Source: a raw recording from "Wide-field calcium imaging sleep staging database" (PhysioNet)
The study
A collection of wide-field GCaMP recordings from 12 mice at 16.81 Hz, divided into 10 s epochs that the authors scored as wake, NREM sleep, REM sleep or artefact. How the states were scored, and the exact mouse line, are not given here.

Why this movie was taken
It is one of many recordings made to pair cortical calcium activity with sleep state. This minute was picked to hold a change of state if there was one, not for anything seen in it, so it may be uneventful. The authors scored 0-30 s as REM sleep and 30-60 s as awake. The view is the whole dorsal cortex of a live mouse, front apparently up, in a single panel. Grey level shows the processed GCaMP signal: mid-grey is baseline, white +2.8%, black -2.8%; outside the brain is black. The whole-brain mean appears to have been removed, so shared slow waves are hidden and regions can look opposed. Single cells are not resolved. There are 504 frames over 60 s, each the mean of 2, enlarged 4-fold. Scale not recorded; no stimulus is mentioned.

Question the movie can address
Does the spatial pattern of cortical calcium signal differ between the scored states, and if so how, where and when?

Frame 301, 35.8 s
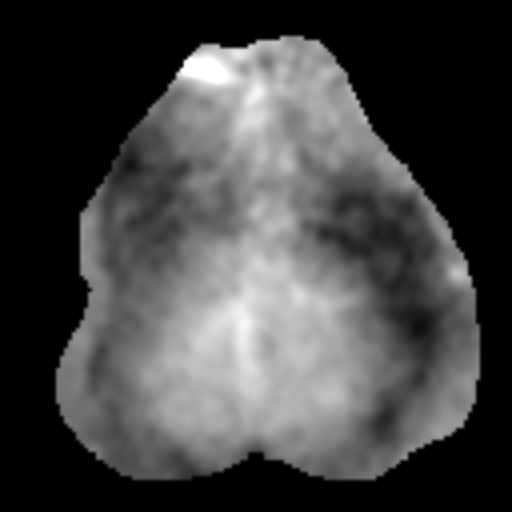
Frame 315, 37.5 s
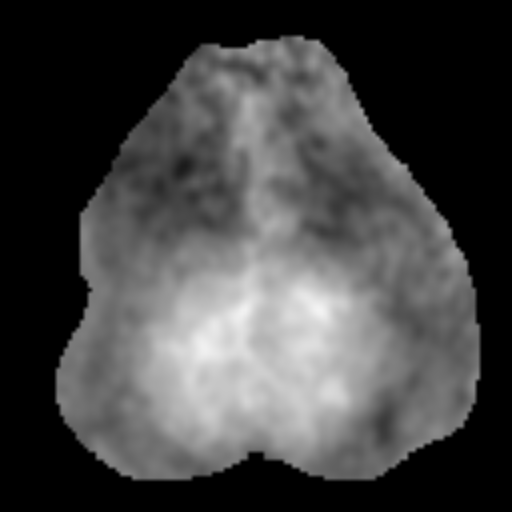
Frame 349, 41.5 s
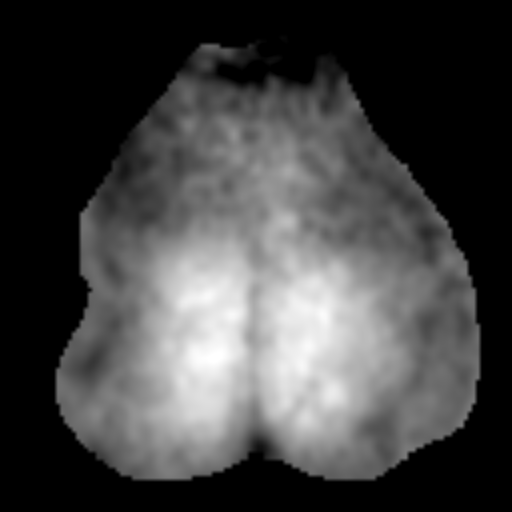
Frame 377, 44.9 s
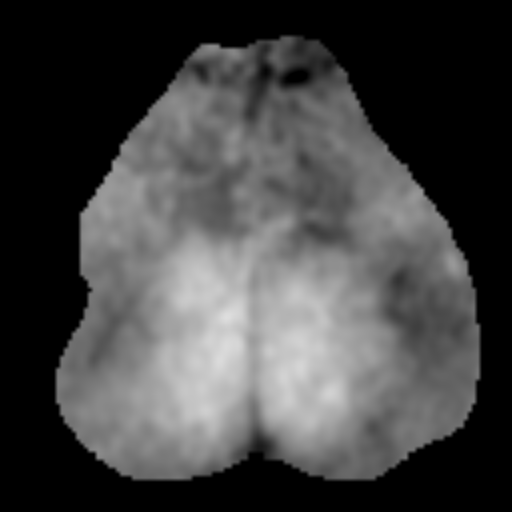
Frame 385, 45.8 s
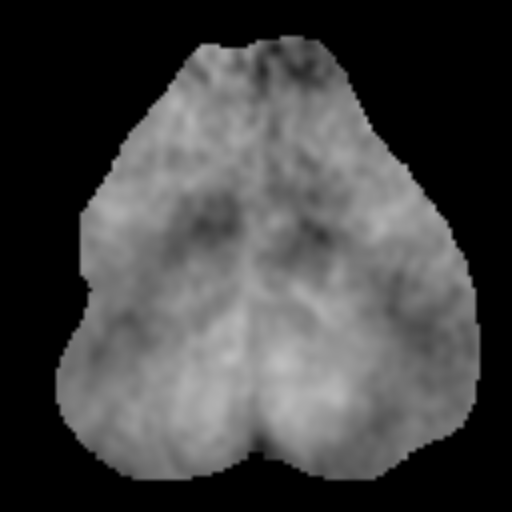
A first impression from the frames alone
Two classes of vessel-like lines take opposite signs in the same frames, suggesting arterial dilation inside the sensorimotor lows. Seen: a dark oblique streak recurs at nearly the same place inside the anterior low at 35.8-37.5, 44.9-45.8 and 47.2-48.9 s. At 47.8 s it is nearly black while the sinus and tributary veins are bright lines. Mean removal should shift all GCaMP-free vessels together, so it cannot by itself produce both signs. Known: during running and arousal arteries dilate, while large draining veins can lose blood. Inference: part of each sensorimotor low may be arterial blood gain (absorption) rather than reduced neuronal calcium. The opposite vessel signs would then mark a coordinated artery-vein response.

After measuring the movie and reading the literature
Dark streaks oppose veins but resemble tissue
In one mouse, two thin fixed streaks in the right frontal cortex darken whenever a neighbouring vein brightens, but they follow the surrounding brain tissue and many other dark lines do the same, so dilating arteries are not shown.

The tests that would settle arterial dilation (vessel anatomy, green reflectance, uncorrected fluorescence, movement) cannot be run on this record. Those that could be run mostly go against it.

The dark streak is real, and there are two: one oblique (A), one transverse (B), in the right anterior cortex. In 3 of 3 episodes both are 0.34-0.61% darker than their flanks, darker than at least 99.7% of random lines, though I chose them by eye. At 47.8 s the tributary veins and sinus are bright while both streaks are dark.

The opposition is not an event of the sensorimotor lows. It runs through the whole minute (r -0.87), within REM and within wake. In three other movies of the same mouse B opposes the vein in 3 of 3 and A in 2 of 3, with the third borderline. No other mouse showed an obvious second class of line, 0 of 2 by eye.

Subtracting a uniform mean cannot create the effect, as the first reader argued; line contrast is unchanged by it. But opposite sign does not make the streaks vessels. Against a ring of nearby tissue, the tributary goes the other way in 12 of 12 tests above 0.5 Hz, as expected where indicator is scarce. The streaks go the same way as tissue in 16 of 16 tests at 0.5-2 Hz, though only 8 of 16 exceed chance, and A reverses weakly at 2-4 Hz in this movie. Other dark lines behave alike: of 17 picked by the same rule, 14, 5 and 12 oppose the vein in the three movies not used to pick them, and 4 do so in all four. Strips of tissue beside vessels explain this most simply.

Blood is not excluded. The streaks are narrow, and their opposition to the vein fades above 0.5 Hz. But they darken from REM to wake, whereas arterioles constrict on waking (PMC7758068; PMC9941497), and their lead over the vein in this movie is not reproduced. A probably same-group correction admits overcorrection (PMC5648115), which would turn blood gain bright.

The wider claim also gains little. Masking both streaks leaves 87-89% of the right low in the stronger episodes and about 60% in the weak one at 44.5-46 s; filling every dark texture leaves 61-67% and 37%. Diffuse absorption is untested.

The nearest known result is an early draining-vein haemoglobin loss before arterial gain at locomotion (PMC11931294). What remains here is a pattern of thin lines in one mouse, cause untested. A vessel image and raw green reflectance would decide.

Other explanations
1. Arterial dilation with venous blood loss (first reader), about 20%. For: narrow, fixed, slow, opposite to veins; B repeats in 3 of 3 movies of this mouse. Against: streaks follow tissue at 0.5-2 Hz (16 of 16 positive); 4 of 17 control lines behave as consistently; streaks darken from REM to wake although arterioles constrict on waking (weakened by later movement); the 0.36 s lead over the vein in fc6 is not reproduced (fc10 -0.48/-0.12, fc1 +0.60/+0.71, fc2 -0.71/-0.36 s). Untested: anatomy, reflectance.
2. Haemoglobin-correction residue whose sign differs between vessels or depths, about 18%, able to coexist with either. For: slow part dominates; a probably same-group method admits overcorrection (PMC5648115). Against: does not predict fast agreement with tissue. If blood is overcorrected, blood gain looks bright, so the sign cannot be read.
3. Brain movement, under 5% for the streaks. For: large bright frontal flashes in the same frames. Against: single-trough profile, lasting seconds to tens of seconds.
4. Noise, under 1%: pattern repeats across episodes and recordings.
Could processing have made it? Subtracting one mean from all pixels cannot: adding a uniform trace changes line contrast by under 1e-15. Per-pixel regression of the mean, spatial smoothing or the haemoglobin correction could change it and are unknown. Averaging 2 frames and choosing this minute cannot make a fixed line, and B recurs in other minutes. The display range hardly saturates.

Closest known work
Nearest: PMC11931294 (opened): at locomotion onset large draining veins lose haemoglobin before pial arteries gain it. Same: opposite artery/vein signs in awake mice. Differs: haemoglobin measured, vessels identified, running tracked, and the vein later rises too; here opposition lasts the whole minute. Left as new: only that fixed thin lines oppose veins in one mouse's processed GCaMP across REM and wake, nature unproven.
PMC7758068 (opened): arterioles dilate in REM and constrict within seconds of waking; opposite in direction to a dilating-artery reading of the state change.
PMC9941497 (opened): the same for pial arteries, not seen in venules.
PMC12119086 (opened): activity-independent GFP changes by about 1% with vessel diameter. Same kind of contamination; not GCaMP in sleep.
PMC5648115 (opened): transcranial GCaMP6 at 16.8 Hz, one-reference ratio correction, possible overcorrection. Probably similar method (inference).
PMC10592480 (opened): judges correction by how well vessel-like artefacts vanish.
PMC7556878 (opened): locomotion dilates arteries in somatosensory cortex; no widefield sign test seen.

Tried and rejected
My first account, that veins oppose tissue because the mean was removed, is withdrawn: uniform subtraction leaves line contrast unchanged. Regression on the line's own flank is biased negative by noise and gave A -0.39 at 2-4 Hz and positive vein slopes at the slowest band (tributary +0.21, sinus +0.37); replaced by the independent ring. Vein lag: not reproduced. Correlation with the vein as a vessel test: random lines span -0.85 (1st percentile) to +0.88 (99th), 22% below -0.5; A and B are in the extreme 0.6%. Correlation maps of right anterior cortex, fc6 against others, 0.84, 0.51, 0.73, but mean r on A only -0.09 to -0.24 there. Hessian ranking failed on a library argument and was replaced by contrast rank.

